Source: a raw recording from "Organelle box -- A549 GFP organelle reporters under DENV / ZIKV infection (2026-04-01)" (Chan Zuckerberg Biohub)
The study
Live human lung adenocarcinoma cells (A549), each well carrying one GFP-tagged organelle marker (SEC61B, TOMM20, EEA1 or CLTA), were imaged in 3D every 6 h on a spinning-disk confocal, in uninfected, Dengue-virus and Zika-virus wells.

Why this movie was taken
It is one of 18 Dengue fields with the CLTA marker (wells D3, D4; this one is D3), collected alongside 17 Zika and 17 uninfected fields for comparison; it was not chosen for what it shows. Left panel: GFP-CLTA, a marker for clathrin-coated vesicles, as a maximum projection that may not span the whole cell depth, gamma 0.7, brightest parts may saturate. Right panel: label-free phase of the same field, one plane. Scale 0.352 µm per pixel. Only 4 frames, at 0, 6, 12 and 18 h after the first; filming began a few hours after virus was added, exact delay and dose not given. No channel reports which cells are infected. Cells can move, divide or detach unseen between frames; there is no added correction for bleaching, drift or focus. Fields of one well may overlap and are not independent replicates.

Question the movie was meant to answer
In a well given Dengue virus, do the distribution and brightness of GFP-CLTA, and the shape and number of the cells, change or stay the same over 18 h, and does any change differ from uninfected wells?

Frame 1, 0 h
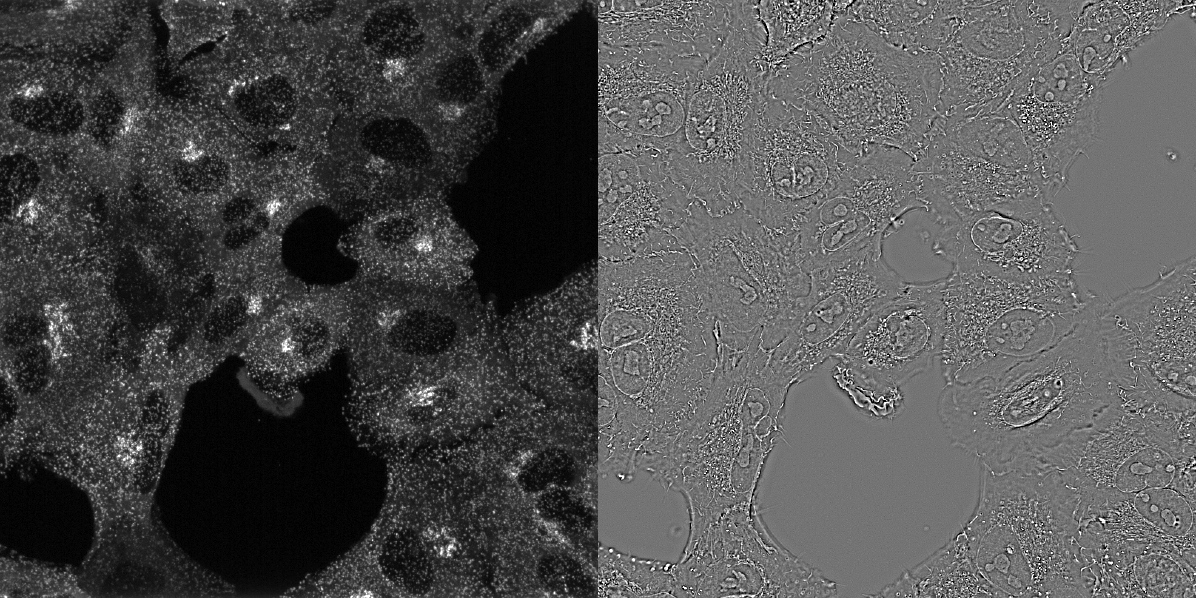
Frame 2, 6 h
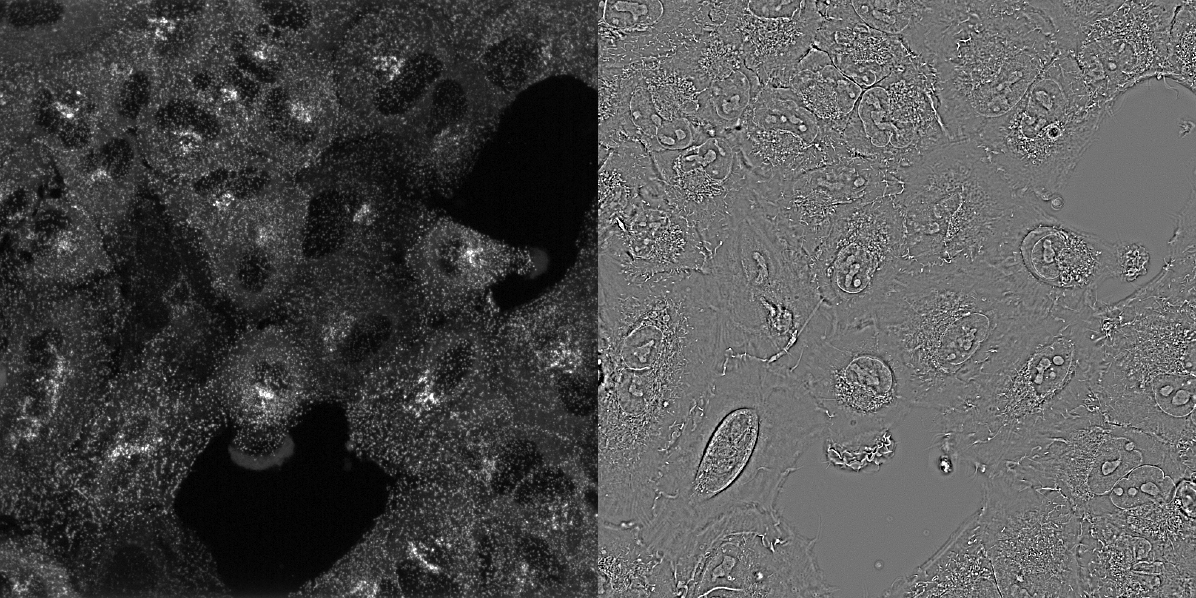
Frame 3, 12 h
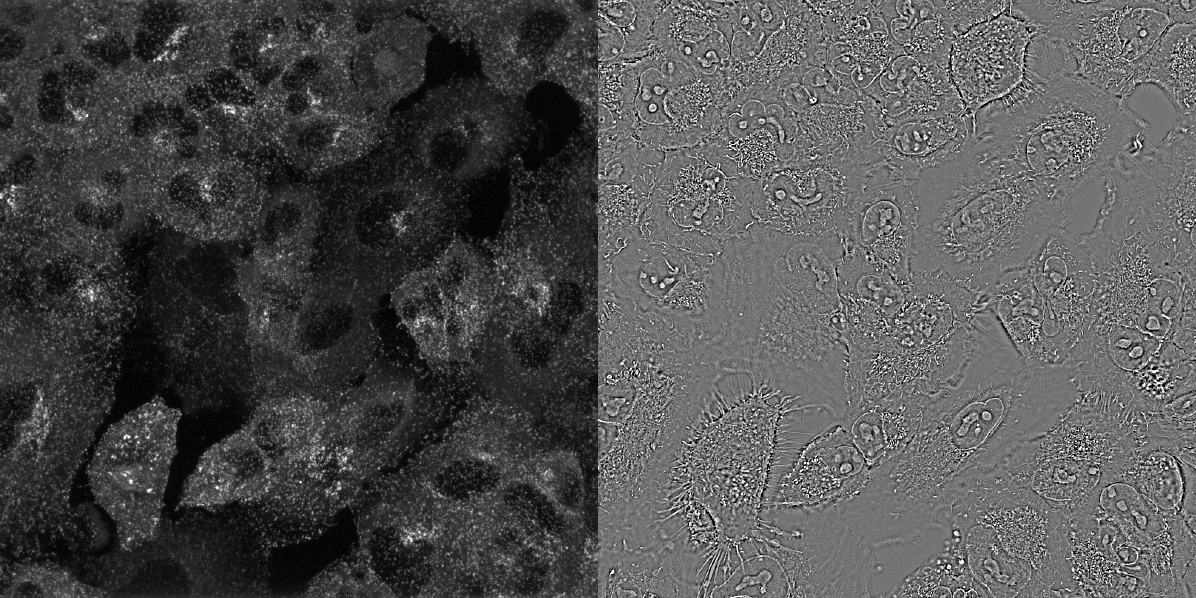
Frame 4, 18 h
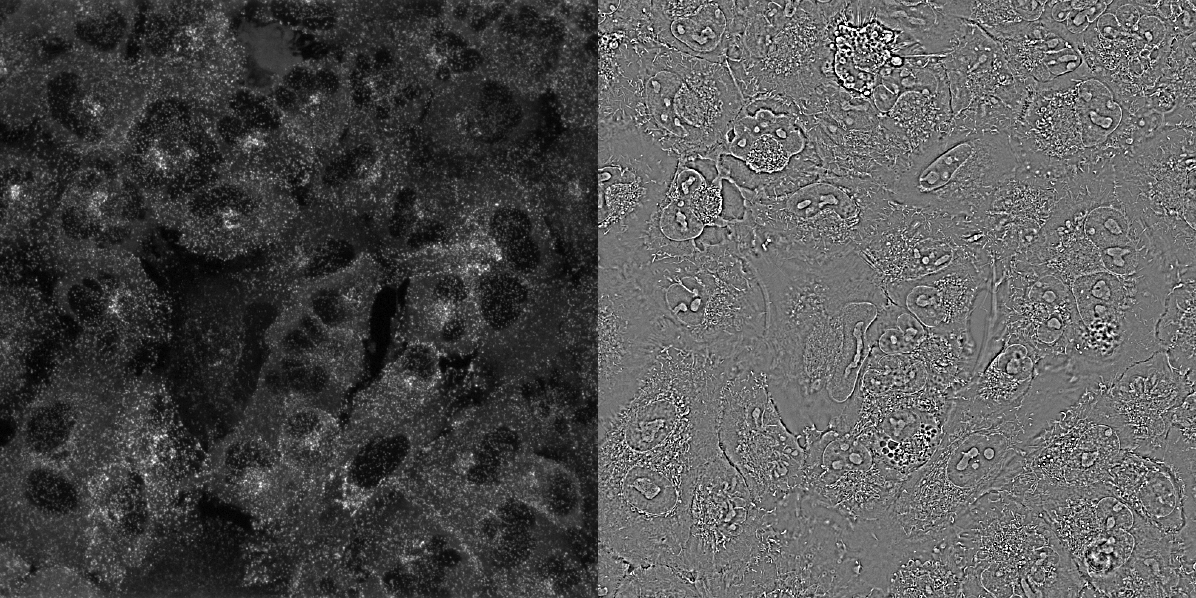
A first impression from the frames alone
Nuclei bend around a central granular mass that often holds the clathrin cluster. Seen: several nuclei become lobed, crescent-shaped or partly ring-like around a granular centre at 12 h, more clearly at 18 h, and in some cells GFP-CLTA dots or a cluster lie in the concavity. Known: flaviviruses can gather ER and replication sites near the nucleus, and the centrosome and Golgi normally sit beside the nucleus and can indent it. Inference: a growing perinuclear compartment may be pressing on the nucleus while the trans-Golgi stays at its centre. Crowding could produce the same shape, and infection is unmarked.

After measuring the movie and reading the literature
Nuclei curve around a granular mass in dengue wells
In a dengue-exposed well, 9 of 32 nuclei at 18 h were bent around a granular patch that usually held the clathrin cluster, against 7 of 57 in uninfected wells; this fits the known way these viruses dent the nucleus, but infection was not marked and normal crowded cells show the shape too.

What cannot be tested comes first: no channel marks infected cells or the ER, so neither virus nor a pushing compartment can be shown as the cause.

The shape is real. In the upper part of this Dengue field, nuclei are crescent-shaped, lobed or nearly ring-like around a round granular patch. I counted about 4 at 6 h, 7 at 12 h and 9 at 18 h, so it starts earlier than the first reader said. The clathrin cluster lay in or at the mouth of the hollow in 4 of 4, 7 of 7 and 8 of 9. That is weak evidence, since the cluster normally sits beside the nucleus. The maximum projection creates some false notches in GFP (two at 12 h are convex in phase), but the main examples bend in the phase plane too.

Specificity is uncertain. In partly blinded tile counts, indented nuclei rose from 1/23 to 9/32 here, 3/24 to 9/24 in the same well's other field, 1/21 to 3/22 in the second Dengue well, 2/27 to 9/38 in Zika and 0/34 to 7/57 in two uninfected fields. Per nucleus, well D3 exceeds uninfected (18/56 vs 7/57, p=0.013). With tiles as the unit this weakens to p=0.058, and to p=0.08 two-sided when matched for density. All Dengue (p=0.10) and Zika (p=0.34) do not differ from uninfected. Automatic solidity showed no separation, though its outlines were poor.

Two explanations remain close. A replication compartment denting the nucleus in some D3 cells (about 50%) fits the geometry and the direction of the counts: at 18 h in the densest tiles, D3 9/26 and Zika 9/32 against uninfected 3/27. Ordinary centrosome- and Golgi-side indentation, seen more in crowded cells (about 40%), fits the uninfected cases, the early onset and the weak second Dengue well. Against crowding alone, the sparser D3 field has the highest rate.

The archive has no paper. The nearest known work, PMC8699624 (opened), describes a Zika viroplasm beside a nucleus distorted into a concave bean shape, with centrosome and Golgi closely associated, and similar DENV-2 viroplasms that mature at 48 h. PMC13517270 and PMC10754076 (opened) describe related perinuclear compartments. What is left as new is at most a live, label-free view with clathrin in the hollow, and only if these cells are infected. Staining for NS3 or dsRNA, ER and TGN46, comparing positive and negative neighbours at equal density, would decide it.

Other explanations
1. Ordinary centrosome/Golgi-side indentation, more visible as cells crowd: about 40%. For: present in 7/57 uninfected nuclei at 18 h (0/9 in sparse tiles, 7/48 in denser ones); cluster beside the nucleus is normal; early onset; main field cell cover 0.98 at 18 h against 0.81 and 0.88 uninfected. Against: DENV1_6 is 9/24 at cover only 0.75, and density strata still lean to D3. My earlier pooled density count, 0/36 vs 7/55, mixed time with density and is withdrawn.
2. Well difference or early cell stress giving misshapen nuclei: about 8%. For: excess mostly in one well; dying cells in Dengue fields. Against: curved nuclei keep smooth outlines and nucleoli.
3. Imaging artefact: about 2% as the whole cause. It does make some false GFP notches, but the main examples bend in the phase plane too. Softer phase in uninfected1_3 may under-count control indentations.

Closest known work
PMC8699624 (opened), the nearest. Zika forms a compact perinuclear viroplasm, mature in 79% of infected cells at 24 h and toroidal in 60%; the nucleus is 'typically distorted into a concave bean-like shape' beside it; centrosome and Golgi MTOC are closely associated; DENV-2 forms similar toroidal viroplasms, mature at 48 h. Same: geometry and virus family. Differs: stained infected cells; bean shape stated for Zika; here live A549, phase plus CLTA, no infection marker. Its Figure 1 caption suggests panels a-h show this; not viewed.
PMC13517270 (opened). Zika NS3 alone builds a similar structure at the nuclear periphery with Golgi and centrosome. No CLTA; no match for my nuclear-shape terms.
PMC10754076 (opened). Live imaging of Zika ER compartments converging beside the nucleus; Dengue also replicates in perinuclear compartments. No match for nuclear-shape or Golgi terms.
PMC7290758 (not opened, abstract). Golgi arrangement around the nucleus changes normally with the cell cycle.
Left as new: at most a live, label-free view with CLTA in the hollow, if the cells are infected.

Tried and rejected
Automatic segmentation of GFP-dark areas: no separation, but also ragged outlines, gaps counted as nuclei and false notches, so neither support nor a usable null.
Pooled density argument from a check: withdrawn, because 27 of the 36 sparse-tile uninfected nuclei were at 0 h.
CLTA cluster prominence (20 brightest peaks over median) fell in every field: main 4.70 to 3.77, DENV1_6 4.89 to 3.65, DENV2_3 3.86 to 2.94, Zika 5.02 to 3.97, uninfected 4.19 to 3.90 and 4.97 to 4.42. Uncorrected for bleaching, focus and density; a lead only.
Folder 'other9' was already decoded but unidentified; segmented in a check, used in no claim.
Several hand-placed crops in a check missed their nuclei and are not relied on.

